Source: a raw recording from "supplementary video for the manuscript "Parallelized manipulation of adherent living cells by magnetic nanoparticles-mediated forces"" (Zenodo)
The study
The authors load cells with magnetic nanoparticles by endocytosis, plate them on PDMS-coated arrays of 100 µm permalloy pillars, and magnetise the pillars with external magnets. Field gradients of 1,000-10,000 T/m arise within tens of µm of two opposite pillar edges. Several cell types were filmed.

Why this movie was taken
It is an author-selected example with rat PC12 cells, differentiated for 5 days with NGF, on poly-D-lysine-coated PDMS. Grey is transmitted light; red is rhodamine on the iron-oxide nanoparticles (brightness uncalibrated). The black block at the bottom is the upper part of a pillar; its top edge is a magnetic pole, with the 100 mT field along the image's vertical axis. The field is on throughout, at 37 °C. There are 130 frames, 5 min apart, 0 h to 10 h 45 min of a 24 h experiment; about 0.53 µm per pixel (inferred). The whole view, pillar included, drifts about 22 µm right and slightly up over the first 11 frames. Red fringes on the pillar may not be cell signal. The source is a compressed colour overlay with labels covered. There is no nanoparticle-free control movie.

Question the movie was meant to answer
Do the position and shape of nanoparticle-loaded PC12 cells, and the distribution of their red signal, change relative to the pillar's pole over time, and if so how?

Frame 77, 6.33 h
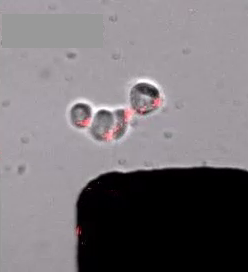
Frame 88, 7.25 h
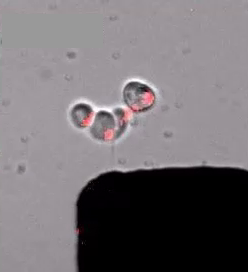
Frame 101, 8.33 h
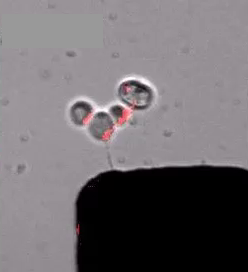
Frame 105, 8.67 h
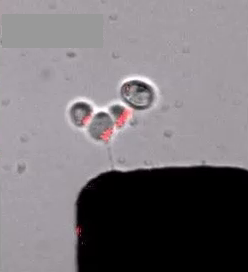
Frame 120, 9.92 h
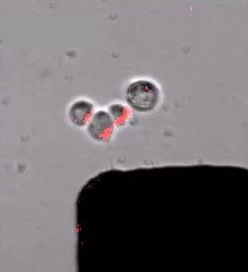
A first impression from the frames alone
A cell sends an unlabelled strand along the field axis to the pole; a faint line may span much of the gap before it darkens. Frames: a dark nub appears near 5.1 h. A very faint straight line may already reach well into the gap near 6.3 h. The strand darkens near 7.25 h and visibly meets the pole edge by about 7.8 h. It then stays straight for about 3 h with a fixed pole end, even as its base shifts 3-4 µm sideways. Established: filopodia usually extend within minutes, and membrane tethers need sustained force. Inference: growth followed by slow contrast gain over hours fits a thin tether, retraction fibre or early neurite that later fills with material better than one burst of filopodial growth. This strand is the only structure in the field that extends clearly poleward.

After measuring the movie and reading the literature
Magnet-facing thread reaches pillar: already reported by the authors
A rounded, nanoparticle-loaded nerve-like cell put out one very thin thread towards a nearby magnetised pillar over about two hours, and the authors had already described such "neurite-like tubes" in this same video.

What cannot be tested comes first: there is no field-off or particle-free movie, so a magnetic cause stays an inference, and the fields were chosen by the authors.

A rounded, unbranched cluster of NGF-treated PC12 cells sits above a magnetised pillar. From its pole-facing side one hair-thin thread appears and ends on the pillar's edge (1 thread, 1 group). It is real: best-line contrast is 0.8 ± 0.3 grey levels before it forms, 14-15 at about 8.4 h, and 5-9 later. It is visible in single frames, so averaging did not create it, and no duplicate frames were found.

It starts as a short segment at the cell at 5.7-6.1 h. The pole-side third stays within noise until 7.7 h and is occupied by 7.75-8.1 h. The first reader's faint line spanning much of the gap at 6.3 h is not demonstrated, though a very faint one is not excluded. Nor is there steady filling. Dark packets lie near the cell, then mid-gap, then at the pole, but two frames run backwards and contrast later fades. The pole end stays fixed; most of the base's sideways shift preceded contact. 'Unlabelled' is weak, because the red overlay appears thresholded.

The sister field repeats the event faster: a cell tapers and bridges about 9 µm within one 5-minute interval, then leaves a thread about 30 degrees from vertical. New threads to the pillar edge thus occur in 2 of 2 S11 fields. 'Toward the near pillar edge' describes both; 'along the field axis' does not.

The third movie speaks against a simple pull. No new cell-to-pole thread was seen in the sampled frames. Two processes lengthen away from a pole: a field-parallel thread that later beads and withdraws, and a red-tipped one. Alignment, or even a labelled tip, does not prove attraction. I put magnetic drawing or bias at 60% and spontaneous outgrowth that caught on the edge at about 35%.

The authors already report this. Section 2.5 describes unbranched PC12 cells extending one neurite-shaped membrane tube towards the pillars, thin, waving and poorly adherent, citing both views of this video, and the Figure 4c caption agrees. They also describe elongation, thickening and endosome flow in a cortical neuron.

What is left is the order of events within one tube, a single-case detail at the limit of a compressed overlay, where focus changes along a waving tube could mimic moving packets.

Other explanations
1. Spontaneous filopodium or fine neurite of an NGF-treated cell, direction by chance or by pillar-edge topography, held once it touched: about 35%. For: PC12 cells in S10 extend processes in many directions, including 2 away from poles. Against: both S11 threads end on the pillar edge, but these are author-selected fields.
The following concern time order or origin and overlap with the above:
2. Faint full-length tether at about 6.3 h that later fills (first reader): about 15%. The pole-side third is at zero until frame 93, with marginal sensitivity.
3. Retraction fibre: under 5%. In the frames seen, no cell occupied that stretch and the gap was empty beforehand.
4. Thread grown from a hidden cell on the pillar: about 3%. The first visible segment is at the cell; S10 shows that such outgrowth from a pillar does occur.
5. Projection, averaging or display artefact for the thread itself: under 2%. It is visible in single unaveraged frames and no duplicate frames were found.
The dark packets could be endosomes, tube swellings, or focus change along a waving tube; not separable here.

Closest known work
PMC7555211 (opened: Results 2.4-2.5, Discussion, Methods excerpts, Fig 4 caption): same video, same kind of event. Left over: the order of visibility and the dark packets in one PC12 tube, 1 of 1.
PMC9653228 (opened, keyword passages): PAA-coated particles, field gradient and NGF-treated PC12 neurite direction over 8 days with non-labelled cells in the device as controls; neurite angles, not live thin tubes.
PMC5962660 (opened, keyword passages): review of intracellular magnetic forces; axon towing and filopodia stretching in general.
PMC6334941 (opened, keyword passages): theory of solid bodies moving along membrane tethers, noting bulges on nanotubes; not magnetic pulling in cells.
PMC7018976 (abstract only): beaded membrane nanotubes.
PMC12227070 (abstract only): magnetic placement of recycling endosomes at the cell edge drives actin protrusions, so a pull need not be a passive tether.

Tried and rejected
Whole-image phase correlation was unreliable and replaced by pillar-edge registration. Darkest point per frame was confounded by debris at y about 160, so the band-wise test was used. Red-excess test: flat 6.0 everywhere, uninformative. Ray survey around the cells: usable in the main movie; in S11 left it failed its positive control (it scored about 5 where the known thread is, and 12-21 on rays inside the cell cluster), so its left-field result is discarded. The S10 thread was first thought a replicate, but it lengthens from the pole outwards, so it counts against; a closer look at S10 then gave a second such process. Searches returned the source paper as closest.

